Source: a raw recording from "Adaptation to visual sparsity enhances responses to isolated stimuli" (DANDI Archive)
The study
The authors image genetically targeted neurons of the motion-vision pathways in the optic lobe of living, head-fixed female Drosophila (2-7 days old) viewing light and dark patterns, and ask how these neurons adapt to stimulus sparsity, that is, whether contrast changes are rare and isolated or dense.

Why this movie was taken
It is one of many recordings across ON- and OFF-pathway cell types, not chosen for what it shows. Mi1 neurons (ON-pathway medulla cells; listed genotype +;UASGC6f;R19F01) express GCaMP6f, brighter when calcium rises. One optical plane. Top: fluorescence, fixed contrast. Bottom: difference from each pixel's median in this clip (grey none, white brighter, black dimmer). First minute (0 to 59.69 s) of a 15 min recording; 195 frames, each averaging 4 raw frames, about 0.31 s apart at the stated 13 frames/s (the file also carries a conflicting rate of 3). Which stimuli were given, and when, is not recorded. Spatial scale and orientation unknown. Background subtracted and images smoothed; large alignment jumps undone in 29 raw frames. Remaining whole-image jumps are not neural activity, paired black and white edges may be tissue motion, and speckle is photon noise.

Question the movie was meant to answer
Does calcium in Mi1 neurons change during visual stimulation, and if so where, when and in which direction?

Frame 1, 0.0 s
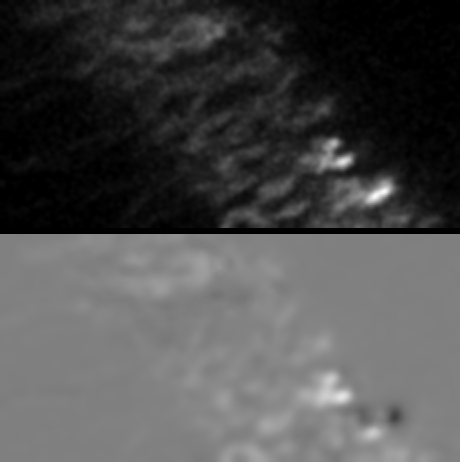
Mi1 neurons repeat across the medulla, one per visual column (PMC5435463), each sending an axon inward with arbors in several layers. From other work, L1 makes more synapses onto Mi1 and Tm3 than onto other medulla cells. Light hyperpolarizes L1, so it releases less glutamate, yet Mi1 depolarizes and gains calcium. The sign flips through inhibitory chloride channels: glutamate-gated GluClα and GABA-gated Rdl both contribute, and removing GluClα from single cell types does not abolish their response, so relief from L1 is only part of the mechanism (PMC6845231). Mi1's probably cholinergic output then helps drive T4, the first direction-selective cells of the ON pathway. Because each column views one small patch of the world, a local brightening should raise GCaMP6f in few columns and a large one in many. The experiment asks how such responses adapt when contrast changes are rare or dense.

At the start, calcium is uneven across the population. Most arbors form a dim mesh of slanted processes, only slightly above their clip median, while one branched cluster near the tissue margin stands well above its own, consistent with raised calcium in probably one or a few columns. Its brighter neighbour shows paired light and dark edges, so tissue displacement explains at least part of its change; its absolute brightness may also reflect more indicator. The weak, widespread elevation could be a shared calcium rise or bleaching later in the clip. A single frame cannot link any of this to a stimulus.

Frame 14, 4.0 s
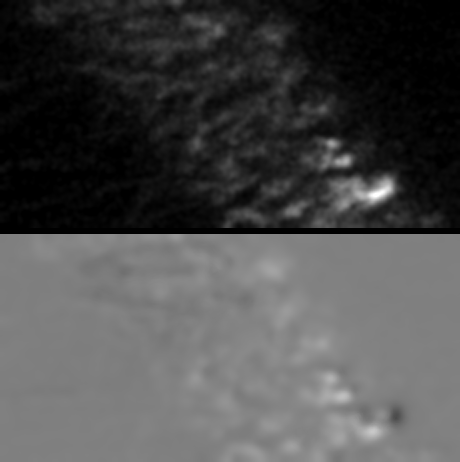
The Mi1 population fires a shared, brief calcium transient: within about 0.6 s GCaMP6f brightens across nearly the whole arbor mesh, then most of the gain is lost by 1.8 s and the mesh is near its clip median by 4.0 s. The fast rise and slower fall fit calcium entry during a short depolarization, followed by clearance and indicator unbinding. So many columns acting together suggest a wide-field brightening relieving inhibition of Mi1, though without a stimulus record this is a guess.

Stimulus light leak is unlikely, because the gain follows the arbors rather than spreading evenly; the darkness of tissue-free areas proves little, since an even background has already been subtracted from each frame. The tissue drifts during this interval, but the same arbors are recognizable throughout and still brighten when followed, so displacement alone does not explain the rise. The branched marginal cluster joins the transient, then falls below its starting level while remaining above median. Its brightest neighbour seems to change little at the peak, but its brightest parts exceed the display range, so a rise there could be hidden; its paired edges persist. The mesh's return to near median within seconds makes bleaching a poor explanation for this rise.

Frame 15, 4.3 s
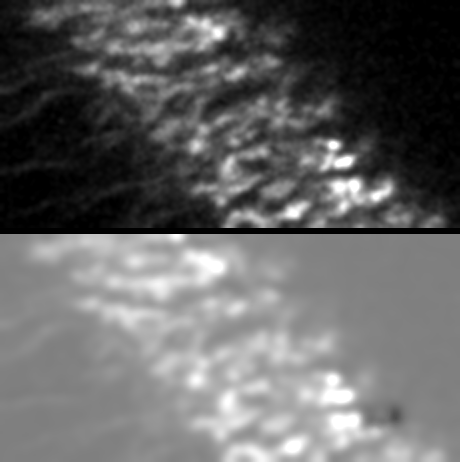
The Mi1 population produces a second shared calcium transient, about 3.7 s after the first peaked. From near its clip median at 4.0 s, almost the whole arbor mesh brightens within one 0.31 s frame. A rise this fast and widespread suggests that many columns depolarize together, probably when a wide-field brightening again relieves L1's inhibition. Two events cannot establish a stimulus rhythm, and a shared brain-state signal remains possible.

Calcium is not confined to the arbors: thin neurites leaving the mesh, probably axon segments, also brighten faintly. Their smaller signal may reflect less indicator volume or weaker calcium entry. The gain is uneven, strongest in compact swellings and the branched marginal cluster, while one marginal patch that was elevated at 4.0 s does not join. The brightest neighbour now brightens in its inner part, but its outer tip stays below median, so displacement still affects it. A small focus shift could sharpen the mesh, but hardly explains such widespread gain without matching losses.

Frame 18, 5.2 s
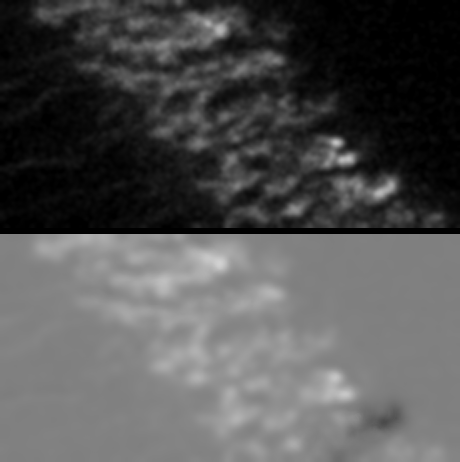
The Mi1 population ends its second transient as collectively as it began. Calcium peaks around 4.6 s, when most of the mesh is as bright as or brighter than at 4.3 s, then falls steeply by 4.9 s and more slowly to 5.2 s, still above median. GCaMP6f itself takes a few tenths of a second to decay, so so quick a fall implies that calcium entry had largely stopped near the peak. Either L1 resumed inhibiting Mi1 after a dimming, or Mi1 responded transiently to maintained light, as other work would allow; these frames cannot separate the two.

The presumed axon segments fade too, so the decline is not confined to the arbors. The branched marginal cluster stays among the most elevated, perhaps because it has more indicator or slower clearance. Its brightest neighbour loses its inner gain early, while its outer part stays below median; slight tissue displacement makes this weak evidence for a true local calcium decrease.

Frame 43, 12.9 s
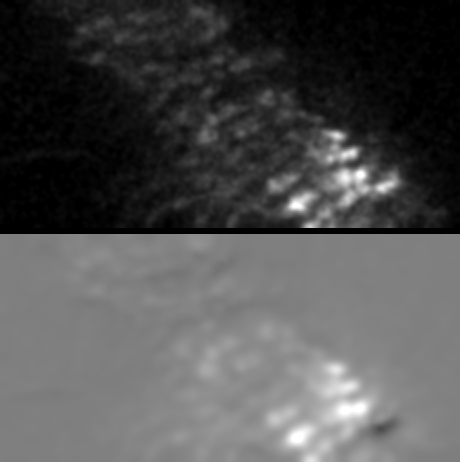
The Mi1 population stops acting as one, and calcium now crosses the column map in sequence. After the shared transient the mesh returns to near median by 6.5 s. Then the outermost arbors on the axon side rise at 7.7 s, the far rows surge at 8.0 s, and the branched marginal cluster follows at 8.3 s, with weaker gains in between. The arbors beside the bright neighbour peak last, at 8.3 to 8.6 s. Because Mi1 columns map visual space, this ordered passage probably reflects an edge or successive brightenings moving across the visual field; a single brain-wide signal would not readily explain it.

The far group then keeps a modest, fading elevation to 11.7 s while the middle stays near median. Marginal arbors rise slowly and brighten strongly at 12.6 to 12.9 s, first those beside the neighbour, then the cluster, with a weaker gain in the adjoining mesh. At 12.9 s the mesh texture changes and a different thin neurite appears, so a focus or tissue shift contributes, though the marginal gain far exceeds its paired loss.

The neighbour itself loses about half its signal by 6.2 s and regains it by 7.4 s. No matching gain lies beside it, so sideways displacement does not explain this; a focus change or a real calcium decrease could.

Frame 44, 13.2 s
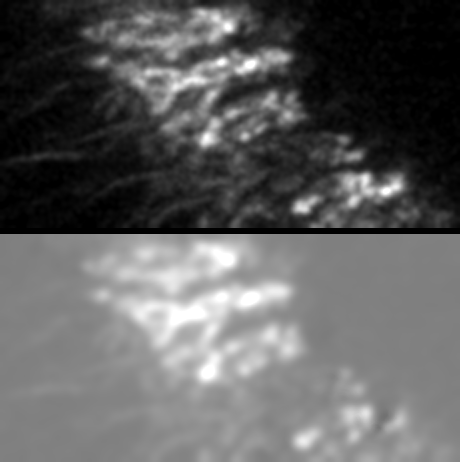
Calcium now surges in the Mi1 columns at the far end of the map. Within one 0.31 s frame the far rows rise three- to fivefold, and the middle block, which had begun a modest rise with the margin at 12.9 s, becomes strongly bright. The columns between the middle block and the branched cluster gain no more: they hold about twice their median level, far less than the middle block, and are nearly skipped. That fairly sharp border fits retinotopy: probably one region of the visual field brightened and relieved inhibition of those columns only. The order, margin first and then middle and far, reverses the sequence at 7.7 to 8.6 s and could come from an edge moving the other way. The weak response of the nearly skipped columns fits separate patches brightening in turn about as well.

Several roughly parallel neurites, presumably axons, brighten beside the active mesh, suggesting that the signal spreads beyond the arbors. The marginal swellings fade unevenly, and one nearly disappears, faster than GCaMP6f decay readily explains. A slight tissue or focus shift probably adds to that loss, and to the neighbour's changed edges, but cannot account for the broad mesh gain, which has no matching losses.

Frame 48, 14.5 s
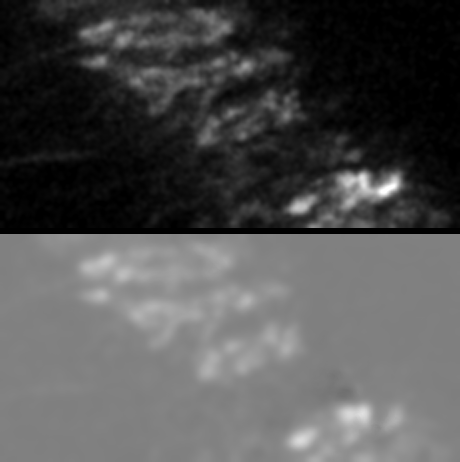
The Mi1 columns now shut down at different times. In the far group, calcium falls from 13.2 s and has lost most of its gain by 14.5 s, as expected if entry stopped and the cells cleared the remainder. The outermost arbors on the axon side are later still: they reach their peak only at 13.5 s. The middle block nearest the nearly skipped columns dips at 13.5 s, rises again by 13.8 s, then fades. Its delay probably reflects a later or second brightening in its part of the visual field. A small focus change could sharpen its swellings, but the far arbors kept dimming.

The marginal arbors beside the bright neighbour and a compact swelling near them stay high throughout, outlasting GCaMP6f's own decay, so entry there probably continues, perhaps under longer-lasting light. The branched cluster does not share this: its paired swellings fade to slightly below median, probably to rest, while the arbors next to them remain active. Neighbouring marginal columns can thus follow different courses. The small gain of the nearly skipped columns also fades. Most presumed axons fade with the mesh, while arbor tips on their side stay elevated, possibly through later drive, slower local clearance or displacement.

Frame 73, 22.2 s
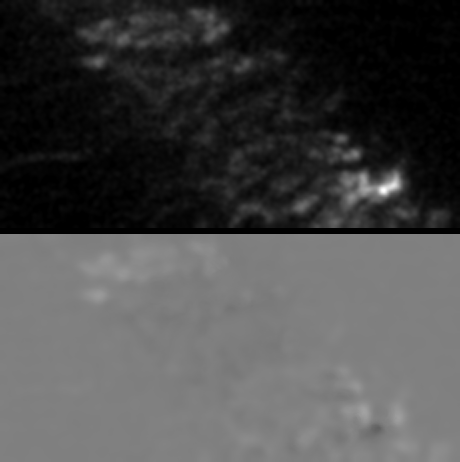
Mi1 columns first finish their separate local responses, then calcium crosses the whole map from the far end to the margin. The arbors beside the bright neighbour and the compact swelling brighten again to a second peak at 14.8 to 15.1 s, joined weakly by the branched cluster, and fade mostly by 18.5 s. The middle block loses its calcium by 15.7 s, while one far row regains a little at 16.9 s. By 18.5 s most of the population is near median.

The new passage starts in the outermost far arbors at 19.7 to 20.0 s. The far rows surge and the middle block joins at 20.3 s; the nearly skipped columns and the branched cluster peak at 20.6 s, and the arbors beside the neighbour at 20.9 s. By 22.2 s most of this is gone. This repeats the far-to-margin order of 7.7 to 8.6 s about 12 s later, as expected if a similar edge or series of brightenings crossed the visual field again.

The branched cluster's paired swellings dim below median at 16.9 and 18.5 s yet keep their shape and brighten at 20.6 s. The dip may simply be rest below a median raised by frequent activity, so inhibition need not be invoked. The bright neighbour's opposed edges at 20.9 s still suggest displacement.

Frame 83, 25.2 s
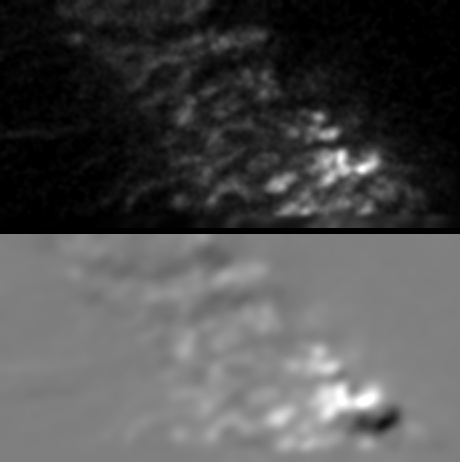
Mi1 calcium falls to rest, then rises again in many columns, margin first, while the whole image jumps. The outermost far arbors keep a modest elevation until 23.7 s and fade by 24.3 s. Over the same period the marginal arbors lose calcium, the branched cluster dipping below median, which fits rest after activity. The arbors beside the bright neighbour begin to brighten by 24.9 s.

By 25.2 s every structure, including the presumed axon, has shifted together by about the width of a swelling. A strip at the image edge is filled in at the same moment, so this is probably a brief alignment jump, although a movement of the fly could have set it off. The neighbour's deep loss is therefore mostly its vacated position, not inhibition. Displacement alone cannot explain the rest: followed to their new places, the branched cluster, the arbors beside the neighbour, nearby swellings and the nearly skipped and middle columns are much brighter than at 24.6 s, while the neighbour itself changes little. The far arbors, partly out of view, stay dim.

This graded gain probably reflects a brightening across part of the visual field, although a focus change may sharpen the mesh and a movement-related state signal is possible.

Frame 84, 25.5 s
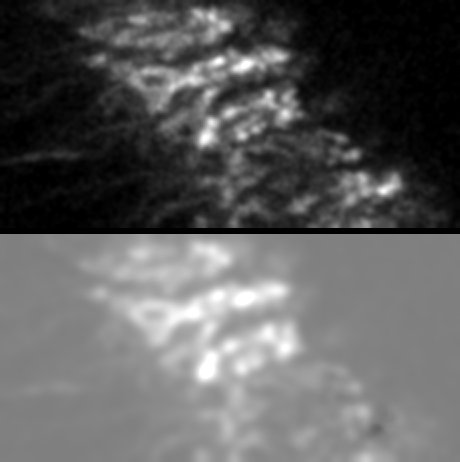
Mi1 activity moves from one group of columns to another within a single 0.31 s frame. As the image slides back to its usual position, the far rows and the middle block go from dim to strongly bright, while the branched cluster, the arbors beside the bright neighbour and nearby swellings, followed through the shift, give up roughly a fifth to two fifths of their gain. The nearly skipped columns do not stay quiet this time: they reach almost three times their median, most strongly on the axon side, so activity is continuous between the groups. Each structure keeps its shape, so realignment alone cannot explain the exchange, although a focus change may add to the marginal fall.

Opposite changes at the two ends of the map argue against a shared movement or brain-state signal as the main cause. More probably, light left one part of the visual field, restoring inhibition of those columns, as another part brightened. The same order, marginal then far and middle, occurred at 12.6 to 13.2 s, and the opposite order at about 8.0 and 20.3 s, each pair about 12 s apart. A repeating stimulus sequence is therefore likely. The neighbour's deep loss nearly vanishes on return, supporting displacement as its cause.

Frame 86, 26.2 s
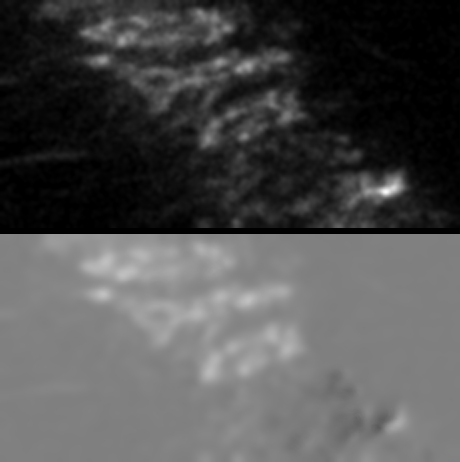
Mi1 calcium entry in the far and middle columns stops almost as soon as it began. The middle block and adjoining far row fall steadily from 25.5 s, losing well over half their gain by 26.2 s, about as fast as GCaMP6f can report, so these cells probably repolarized near the peak. The outermost far arbors lag: their tips on the axon side brighten further at 25.8 s and fade less by 26.2 s. This may reflect later local brightening, although a small tissue shift or focus change could contribute.

Skipped and marginal columns also dim, some below median, probably returning to rest; stronger inhibition by L1 is possible. The bright neighbour's paired edges indicate displacement, so its change is weak evidence of activity. At 13.2 to 14.5 s the middle block rose again and marginal calcium stayed high; neither happens here, so any recurring sequence is not exactly repeated. One presumed axon stays visible while fainter parallel ones fade.

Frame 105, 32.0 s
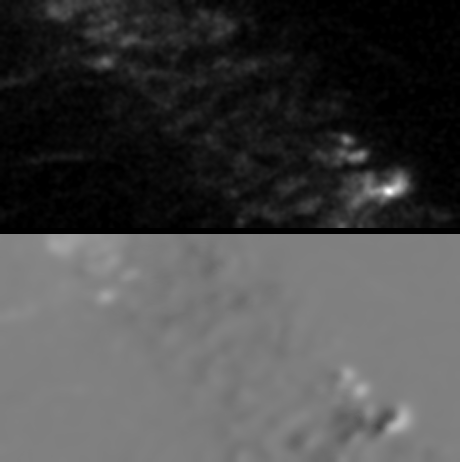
The Mi1 population settles into several seconds of near-rest, then a few outermost columns brighten. The far and middle columns finish clearing calcium by 27.1 s, and by 28.0 to 28.9 s they lie slightly below median. This probably reflects resting calcium below a median raised by earlier activity, though lingering inhibition by L1 is possible. No strong local brightening seems to reach these columns until after 31.1 s.

Marginal arbors regain a little calcium from 28.0 s. At 30.2 s the arbors next to the bright neighbour stay raised while the small paired swellings beside them dip, a difference small enough for tissue movement to explain.

By 32.0 s the outermost far arbors on the axon side gain calcium, together with a nearby thin neurite, while the middle block stays quiet, fitting a small local brightening in the visual field. However, the neighbour's paired edges and the altered mesh texture show that tissue or focus has shifted, so movement may contribute to this gain and largely explain the paired swellings' rise.

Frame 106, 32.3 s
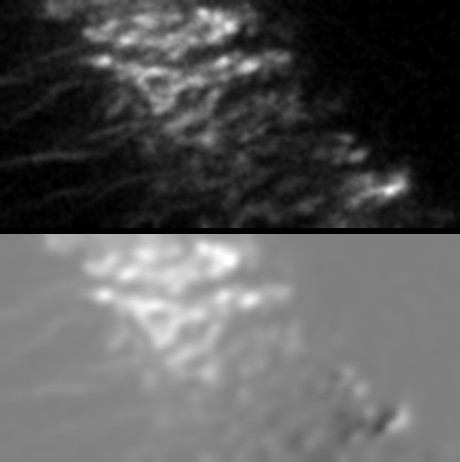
Mi1 columns in the far and middle groups take up calcium together, ending their quiet spell. Within one 0.31 s frame the far rows go from near or below median to strongly bright, and the gain weakens through the middle block to little in the nearly skipped columns. This is largely the same set that surged at 13.2 and 25.5 s, so the same part of the visual field has probably brightened again, relieving inhibition there.

This time no marginal surge comes first: the paired swellings barely change and the arbors beside the bright neighbour stay low. Activity again starts at the far end, as it did at about 8.0 and 20.3 s, and 12 s after the second of these. The outermost arbors on the axon side, already raised at 32.0 s, gain little more, so they lead here as they did before the two earlier far-first surges. The same leading group three times makes local drive likelier than tissue movement for their early rise.

Several parallel presumed axons brighten too, consistent with calcium rising along the cells. The neighbour's paired edges are nearly unchanged, so new displacement hardly explains the surge.

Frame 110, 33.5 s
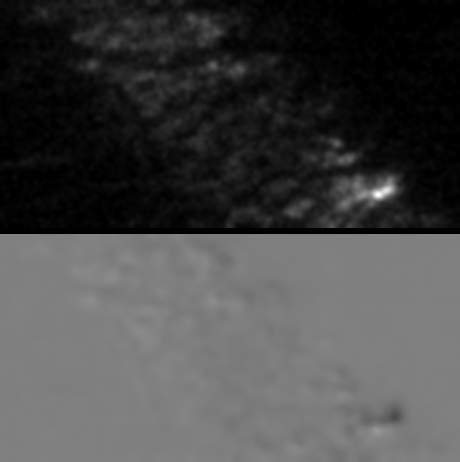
Calcium activity now passes across the Mi1 map from the far columns to the margin, then subsides. The far rows are already falling after 32.3 s. At 32.6 s the middle block reaches its peak, the nearly skipped columns gain moderately and the paired marginal swellings brighten strongly. The arbors against the bright neighbour and the compact swelling near them peak last, at 32.9 s, when the middle and nearly skipped columns have already dimmed. From the first outermost rise at 32.0 s the passage takes about 0.9 s.

This reverses the marginal-then-far order at 12.6 to 13.2 and 24.9 to 25.5 s and repeats the far-to-margin order near 8.0 and 20.3 s, so an edge or successive brightenings probably crossed the visual field in the opposite direction. The two orders have alternated so far, and each recurs about every 12 s.

By 33.5 s most arbors are near median and only one presumed axon remains faintly visible, so calcium entry has largely stopped. From 33.2 s the tissue slides slightly; this explains the neighbour's paired edges, but not the widespread dimming of structures that keep their shape.

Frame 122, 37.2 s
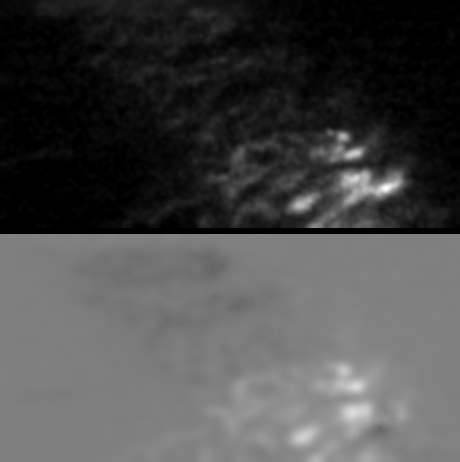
Mi1 calcium rises in two separate places and times, with near-rest between. From 34.2 s the middle block brightens, peaks at 34.5 s at about three times its median together with the margin-facing end of the far row, and has largely faded by 35.1 s. The nearly skipped columns gain much less, while arbors beyond the bright neighbour, at the opposite side of the margin, rise at the same two frames. The outermost far arbors stay below median and the paired swellings stay at rest. A brightening confined to the middle of this part of the visual field, with a second one at its edge, would explain the pattern; the middle columns can thus be driven alone. A tissue shift at 34.2 s sharpens some edges but cannot create so large a regional gain.

Everything is quiet from 35.4 to 36.6 s. The arbors against the neighbour and the compact swelling then rise at 36.9 s, and by 37.2 s all marginal groups surge, with the paired swellings and, more weakly, the adjoining mesh. A faint neurite leaving this side brightens too, while the far arbors stay below median, arguing against a shared state signal. Tissue has shifted, explaining the neighbour's opposed edges and perhaps sharpening the swellings, but not so large a gain.

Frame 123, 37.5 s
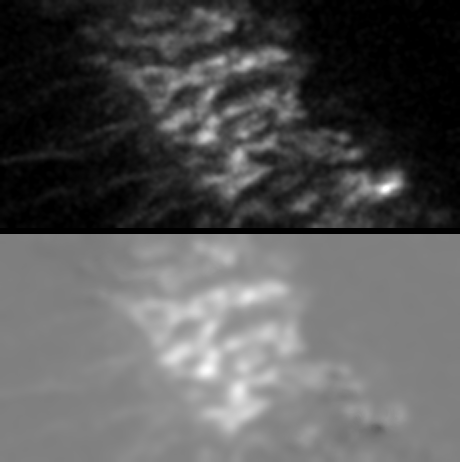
Mi1 activity hands over from the marginal columns to the far and middle columns within one 0.31 s frame. Arbors below or near median at 37.2 s become strongly bright, and the gain extends well into the previously skipped zone, while the paired swellings, the compact swelling and the arbors against the bright neighbour lose about half to two thirds of theirs. Light probably left one part of the visual field, restoring inhibition there, as another part brightened.

This marginal-then-far passage has now occurred near 12.9, 25.2 and 37.2 s, 12.3 and 12.0 s apart, and the opposite passage near 8.0, 20.3 and 32.3 s, again about 12 s apart. Two alternating orders, each on the same interval, make a repeating visual stimulus much likelier than spontaneous activity. The reach within each pass still varies: the zone skipped at 13.2 s responds strongly now, so the drive or the responsiveness of these columns is not identical each time.

Parallel presumed axons brighten with their arbors. The neighbour barely moves, so displacement cannot explain the broad gain, although a small focus change may add to the marginal fall.

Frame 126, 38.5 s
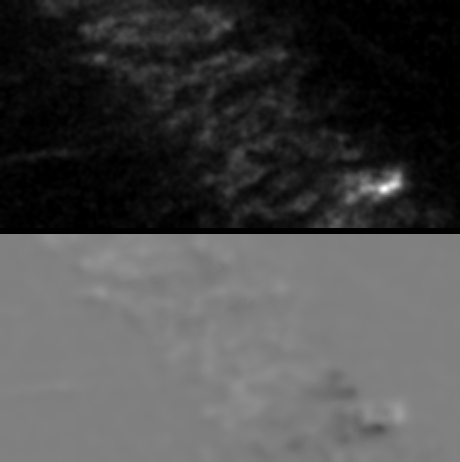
The Mi1 response finishes its passage across the map and then shuts down. The outermost far arbors, only modestly raised at 37.5 s, peak at 37.8 s, when the middle block is already losing calcium. By 38.5 s most arbors are near median, with slight excess in the outermost group, as expected if they were driven last.

The order since 36.9 s, margin, middle and adjoining far rows, then outermost far arbors, mirrors the reverse progression at 32.0 to 32.9 s. The same outermost lag followed the exchanges at 13.2 and 25.5 s. A bright edge or bar probably crosses the visual field in about a second, alternately in opposite directions, exciting each column briefly; separate patches lit in turn would look the same at this frame rate.

Most presumed axons fade, though one remains faintly visible. The bright neighbour's paired edges indicate a tissue or focus shift by 37.8 s, which may exaggerate the outermost gain and explain nearby dips, but not the widespread decay.

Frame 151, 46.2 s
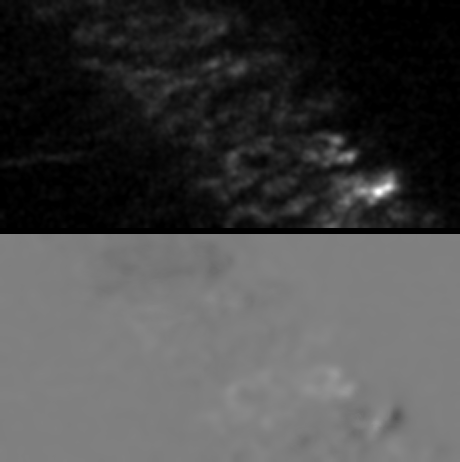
Mi1 calcium rests for about two seconds, rises locally at the margin, then crosses the map from the far end. From 39.7 to 40.9 s the far arbors lie below median, probably at rest. The paired marginal swellings and a nearby strip of mesh then rise alone, peaking at 42.8 s while far arbors stay low, so light probably brightened only their part of the visual field. At 43.7 s the swellings have recovered, and arbors beyond the bright neighbour carry the strongest gain, with a weak one in the middle and previously skipped columns.

The swellings brighten again at 44.3 s, just ahead of a new passage: outermost far arbors peak at 44.6 s, the adjoining far rows at 44.6 to 44.9 s, the middle block at 44.9 s, and the previously skipped columns and the arbors beside the neighbour at 45.2 s. Because the swellings are already active, far and marginal groups overlap and the event looks shared, but its order is far to margin, as near 8.0, 20.3 and 32.3 s, and it comes 12.3 s after the last of these. An edge crossing the visual field, with an added local brightening at the swellings, fits better than one wide-field flash. Faint presumed axons accompany it, and the neighbour hardly changes, arguing against displacement. By 46.2 s most calcium has cleared, with slight excess in the swellings.

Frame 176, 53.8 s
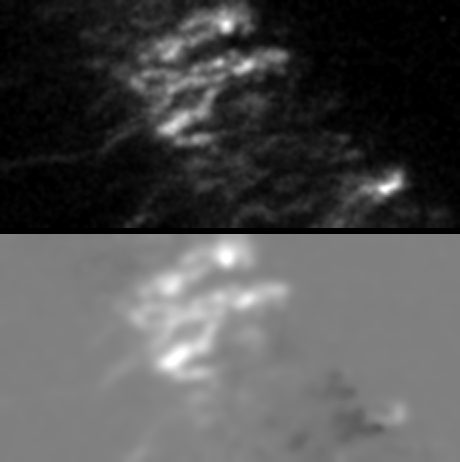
Mi1 calcium crosses the map once more, then separate groups respond strongly in turn. After near-rest at 47.4 s, a far row and arbors beyond the bright neighbour gain calcium by 48.6 s. The next passage starts at 49.5 s in the marginal arbors, fills the middle, previously skipped and cluster columns by 49.8 s, and reaches the far arbors at 50.2 s. This is the margin-to-far order of 12.9, 25.2 and 37.2 s, about 12 s after the last, so the repeat holds. Tissue movement smears the mesh at 49.5 to 49.8 s but cannot produce so ordered a gain.

The far arbors then fade while the marginal zone surges at 50.5 to 50.8 s: a ring of arbors at the edge of view, the curved arbors on the axon side and the paired swellings all brighten, the ring and several others more than at any other time, with a sharp border toward the quiet middle. They dim by 52.0 s and the curved arbors brighten again at 52.3 to 52.6 s, probably under renewed local light.

From 53.5 s the far rows surge with their presumed axons, while the adjoining middle block and the outermost arbors on the axon side hardly respond. These confined responses show that compact groups of columns can be driven separately. Displacement may explain the marginal dips beside the shifted neighbour.

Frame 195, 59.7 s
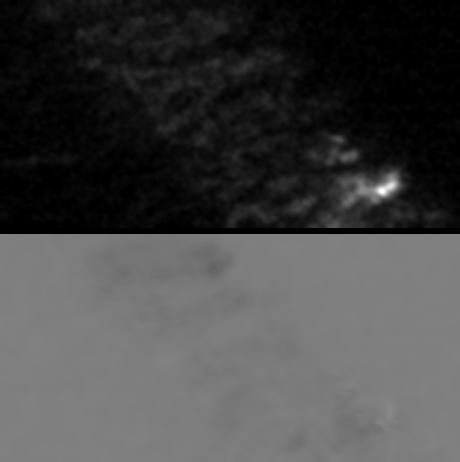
Mi1 calcium lingers in the far rows, then makes one last strong passage from the far end to the margin and rests. The far rows peak at 54.2 s and fade, but one row brightens again at 55.1 to 55.4 s. GCaMP6f decay alone would not produce that regain, so these columns were probably re-excited by a local brightening. The outermost far arbors, below median at 55.7 s, surge at 56.6 s; the far rows, middle and previously skipped columns follow at 56.9 s, and the paired swellings and arbors beside the bright neighbour at 57.2 s. By 57.8 s most calcium has cleared. The swellings flare once more at 58.5 to 58.8 s and are quiet by 59.7 s.

This is the fifth far-to-margin passage, near 8.0, 20.3, 32.3, 44.6 and 56.9 s; four opposite passages fell between, near 12.9, 25.2, 37.2 and 49.8 s. A Mi1 recording from a second fly, over its own first minute, shows rises at nearly the same times, within about 0.6 s, which two brains would hardly share unless the same timed stimulus drove both. Image shifts also cluster around these events, so movement may add to them. Signal at rest in the far arbors ends well below its early level, through bleaching or lower resting calcium, so dips below median need not mean inhibition. Adaptation to sparsity still cannot be tested here.

